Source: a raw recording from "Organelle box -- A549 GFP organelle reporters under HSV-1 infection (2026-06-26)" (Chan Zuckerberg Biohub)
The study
Live A549 human lung adenocarcinoma cells, each well carrying one GFP-tagged organelle marker, are left uninfected or given mCherry-tagged herpes simplex virus 1 (HSV-1) at MOI 3 and imaged on a spinning-disk confocal.

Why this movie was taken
It is one of 32 infected fields (wells B4, C4) with the ACTB marker; 9 uninfected fields (well A4) are the controls. It was not chosen for what it shows. Four panels show one field: top left, GFP-tagged ACTB (actin cytoskeleton), a maximum projection that may not span the cells' whole depth; top right, label-free phase reconstructed from brightfield, one plane; bottom left, the virus's mCherry, which fills infected cells, one plane; bottom right, Hoechst (DNA), one plane. There are 7 frames, at 0, 3, 6, 9, 12, 15 and 18 h after virus was added; 0.352 µm per pixel. Cells can move, divide or detach unseen between frames. Fluorescence is reduced in size and shown with gamma 0.7 and fixed contrast; the brightest parts can saturate. Bleaching, drift and focus are not corrected. Fields of one well may overlap and are not independent replicates.

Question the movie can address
Do the actin signal, cell shape, nuclear DNA stain and viral mCherry change over 18 h after virus is added, and if so when and in which cells?

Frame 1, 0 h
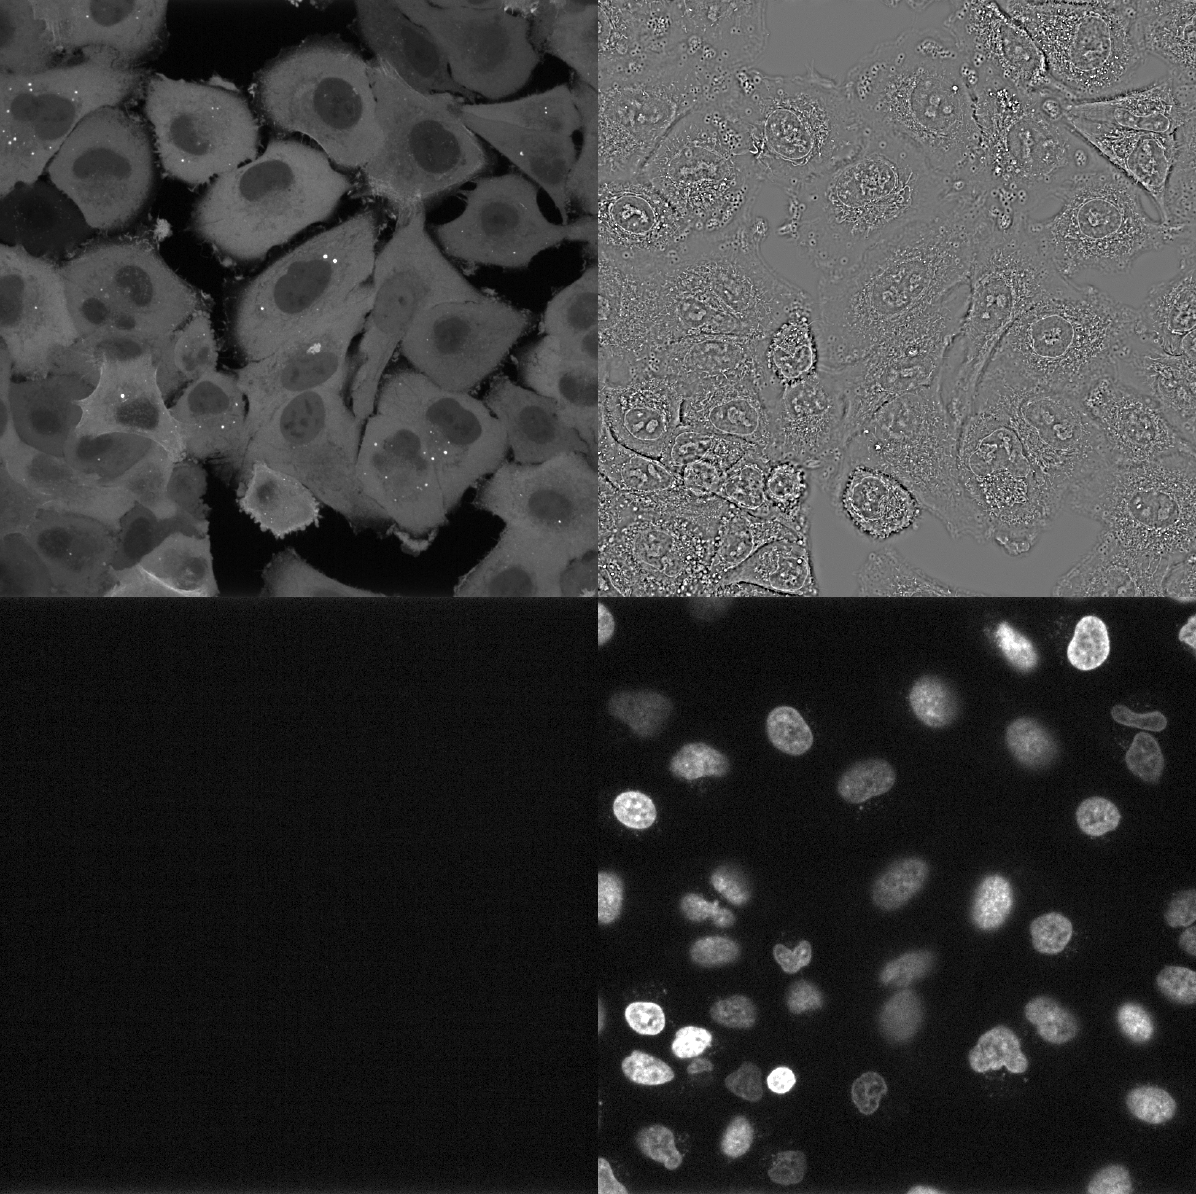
These A549 cells are lung epithelial cancer cells growing as a patchy sheet, and they carry actin as both a soluble monomer pool and filaments that support the cortex, ruffles and adhesions. GFP-ACTB reports both. Here most of it is a diffuse cytoplasmic haze, which probably reflects a large monomer pool plus fine filaments that are not resolved. Nuclei appear as darker ovals, as expected because cells actively export actin. Filament-rich structures stand out at free margins as fringes of short spikes and ruffles, most strongly on a compact cell bordering the gap. A few cells hold bright actin puncta of uncertain nature, and expression varies between neighbours.

In other work, HSV-1 fuses into cells, sends its capsid along microtubules to the nucleus, then transcribes and replicates its DNA there, remodelling chromatin and often rounding the host cell. The experiment asks when these changes appear.

At 0 h no cell shows viral mCherry, as expected before viral genes have been expressed, so this frame cannot show which cells virus has reached. Most cells are flat and spread with clear nucleoli. Hoechst shows mainly oval or lobed interphase nuclei, but a few small, bright ones sit in the crowded corner, so compact nuclei and rounded cells predate any infection effect.

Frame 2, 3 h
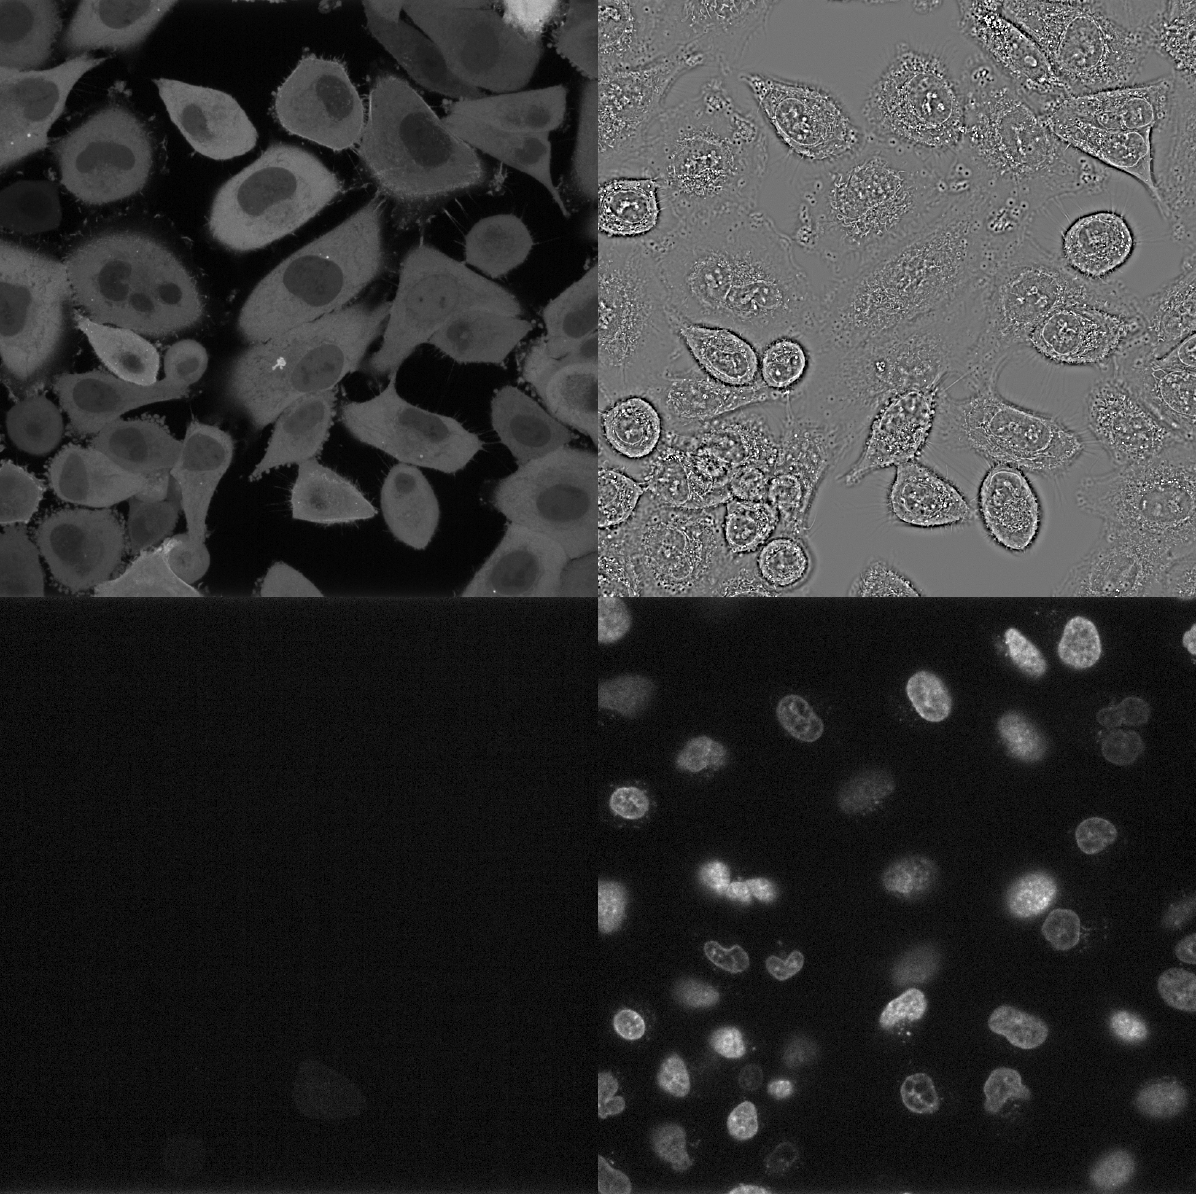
Many cells have pulled in their margins and lost spread area, so the sheet is breaking into separate bodies: cells cover about 74% of the field, down from 88%. One flat cell at the right is now a near-sphere with thin fibres still tethering it to the substrate, and a fringed cell near the top has become a smooth teardrop. The pair beside the lower gap has separated. Such retraction needs adhesion release and cortical actomyosin tension; the ACTB signal fits this, with fewer spiky ruffles and bright puncta, though it stays mostly diffuse.

Viral mCherry is just detectable in two cells, faintly: a compact one in the gap, probably the ruffled cell from 0 h, and a rounded one in the crowded corner. They have probably begun viral gene expression. Most retracted cells lack mCherry. Three uninfected fields gain cover over the same interval, so retraction probably belongs to exposure to virus, although those fields are sparser and come from one well, so handling is not fully excluded.

Several nuclei now show sharper rims and clearer interiors, possibly early chromatin rearrangement, which uninfected nuclei do not show, though focus differs between cells. Bright Hoechst nuclei are dimmer, which bleaching or focus could explain.

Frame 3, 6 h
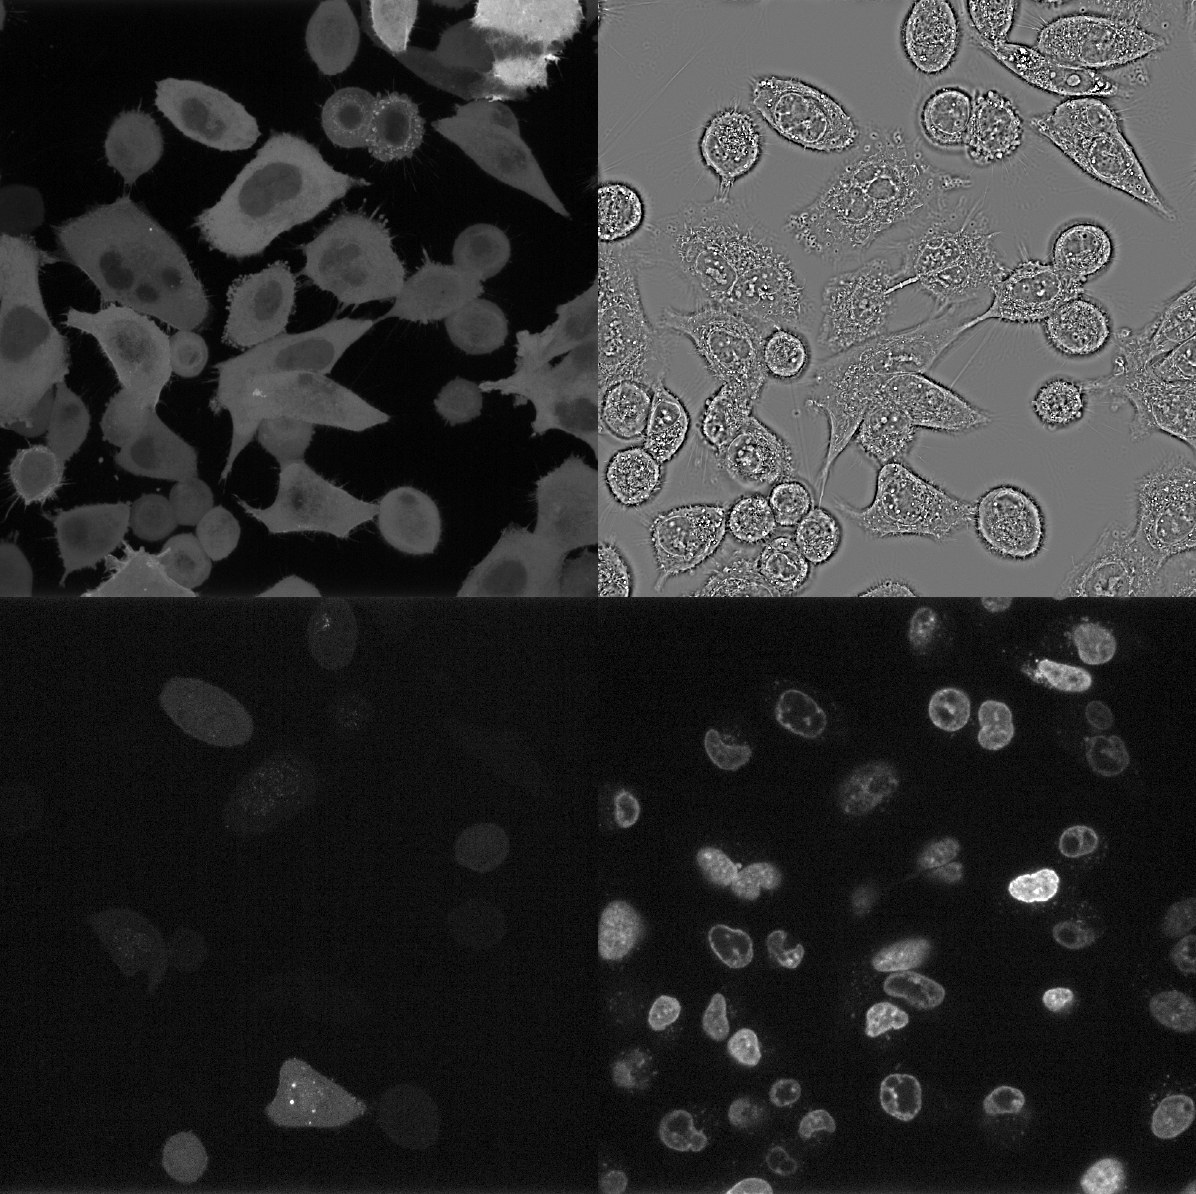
Infection is now openly under way: viral mCherry has gone from two faint cells to about fifteen, several of them barely above background, so cells are starting or progressing through viral expression out of step. The triangular cell in the lower gap, faint at 3 h, is now the brightest and holds a few mCherry puncta, perhaps protein aggregates or assembly sites.

Nuclear change seems to come first in some cells. The teardrop cell and a cell in the left cluster had hollow, rim-stained nuclei at 3 h before showing mCherry, which both now do. Hollow or crescent Hoechst patterns are commoner, in roughly a fifth of measurable nuclei and in none of the uninfected ones, supporting chromatin displacement, as expanding viral replication compartments cause in other work (PMC6832731), although focus still contributes.

Contraction continues, with cell cover down to about 54%: a broad upper cell and its neighbour have probably become the touching round pair, spiky on one side, and spheres are accumulating in the lower-left cluster. Rounding does not track mCherry, since the brightest cell stays spread with actin-rich spikes while some weak or negative cells are round. GFP-ACTB shows changing edges, with no consistent overall loss.

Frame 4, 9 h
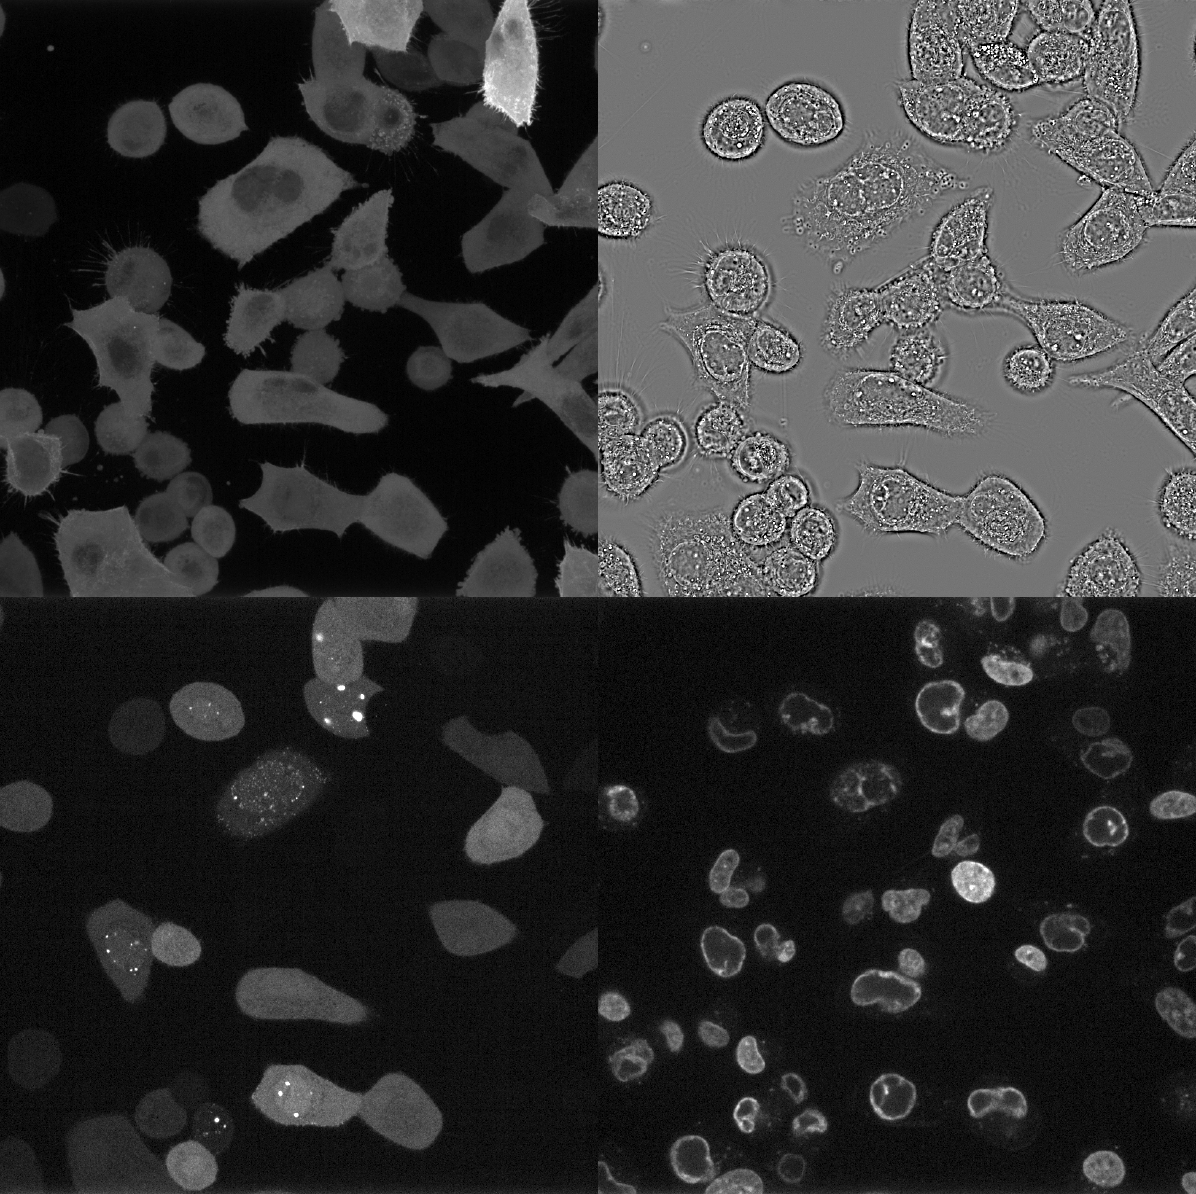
Viral gene expression has accelerated and spread: about twenty-five cells, over half of those in view, now carry mCherry, against about fifteen at 6 h, and most earlier positives are much brighter. Puncta are commoner, large in the cell of the upper touching pair and many and fine in the broad spread cell. In the triangular cell they lie over or beside the nucleus, so they may be assembly sites or aggregates.

The nuclei of positive cells are becoming larger, hollow or lobed Hoechst rims, as expected if replication compartments push chromatin outward. A cell with a crescent nucleus at 6 h has only now become weakly mCherry-positive, again putting nuclear change first.

Rounding proves reversible, so steady contraction was too simple a reading: the sphere beside the triangular cell and two of the right-hand trio have re-spread as their mCherry rose. Conversely, several flat mCherry-negative cells contracted, one leaving long retraction fibres. Early infection or signals from neighbours could do this; uninfected cells in three control fields stay flat and round up mainly to divide. The spiky, mCherry-negative partner of the upper pair already indents its positive neighbour. GFP-ACTB remains diffuse, without clear infection-linked loss.

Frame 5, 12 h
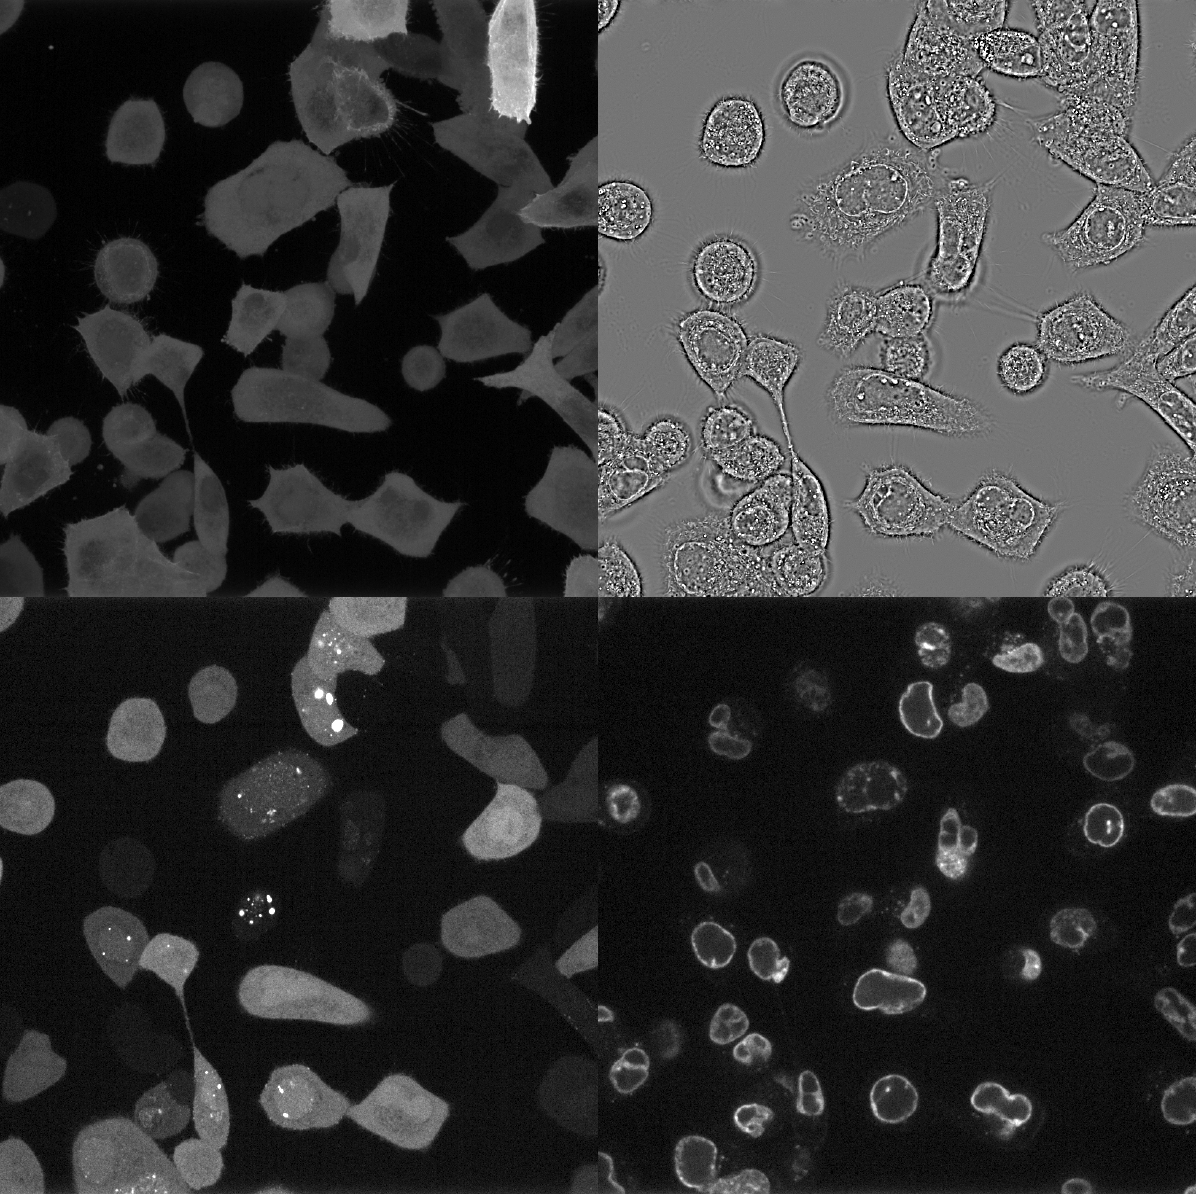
Infection has now reached most of the field: nearly nine in ten nuclei lie in cells with mCherry, though some are faint. New positives include the sphere with radiating actin fibres and the small isolated sphere. Both rounded before mCherry was detectable, so early infection probably explains some of the earlier contraction. Other cells spread again as mCherry rises, including a left-edge cell and the right member of the lower pair.

Viral remodelling of nuclei continues. In the broad spread cell, the chromatin partition between two hollow lobes has largely gone, as merging replication compartments could cause, though the focal plane matters. Over the same interval GFP-ACTB rises by about 40% over its nucleus while falling around it, erasing the dark oval. The cell stays flat with an unchanged footprint, so actin entering the nucleus is likelier than a thicker layer of cytoplasm, though not proved.

One clustered cell has gained intense mCherry puncta over its nucleus with little diffuse signal, so puncta need not follow strong expression; aggregates or engulfed material are possible. The mCherry-negative ruffled cell presses deeper into its positive neighbour. A thin process containing actin and mCherry now links two already positive cells, but nothing shows virus passing along it.

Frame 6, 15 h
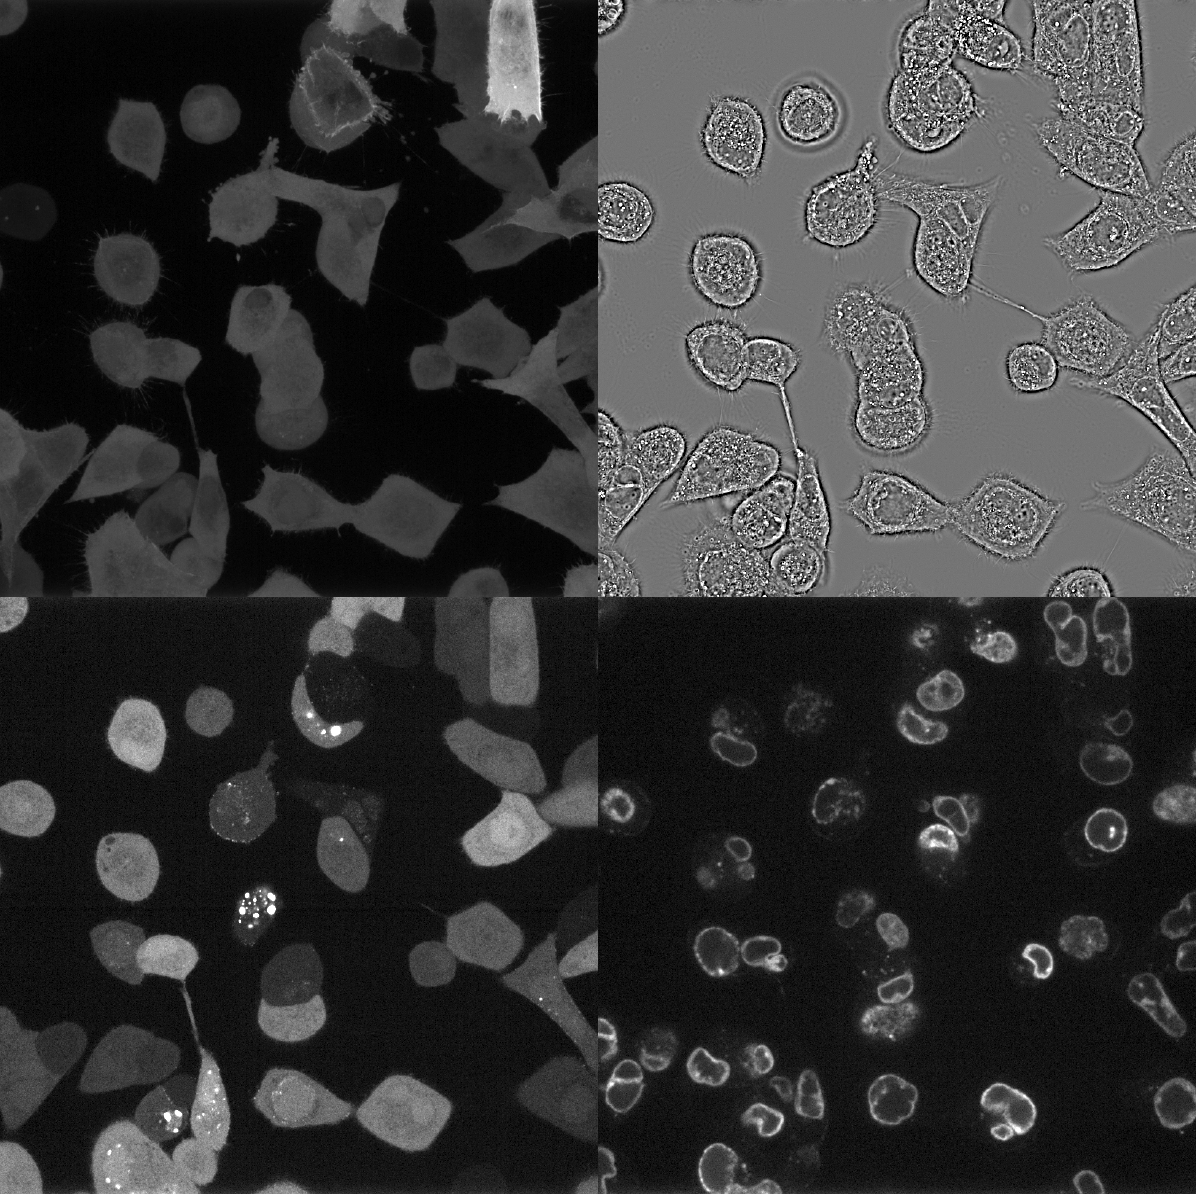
Infection now dominates the field: only one or two cells still lack mCherry, and late starters are catching up fast. The sphere with radiating actin fibres and the elongated ACTB-bright cell at the upper right rise from faint to strong, suggesting steep viral expression once it begins.

Rounding now also strikes cells long positive. The broad spread cell collapses into a ball trailing a stalk, with its mCherry puncta now partly at its edge, and the elongated mCherry-bright cell of the central stack rounds against its neighbours. This late contraction fits cytopathic loss of adhesion, yet it is not universal: in the lower-left cluster a rounded cell apparently spreads again while weakly positive.

Chromatin displacement continues. The small isolated sphere's compact nucleus becomes a thick, hollow rim as mCherry rises, so here hollowing did not clearly come first. The right member of the lower pair exchanges its dumbbell nucleus for a bent, lobed rim with a small separate rim beside it.

The actin-ruffled, almost mCherry-negative cell, pressing on its positive neighbour since 9 h, now covers much of it and leaves only a bright crescent visible; it is perhaps resistant or simply late. GFP-ACTB shows reshaping, without clear infection-linked loss.

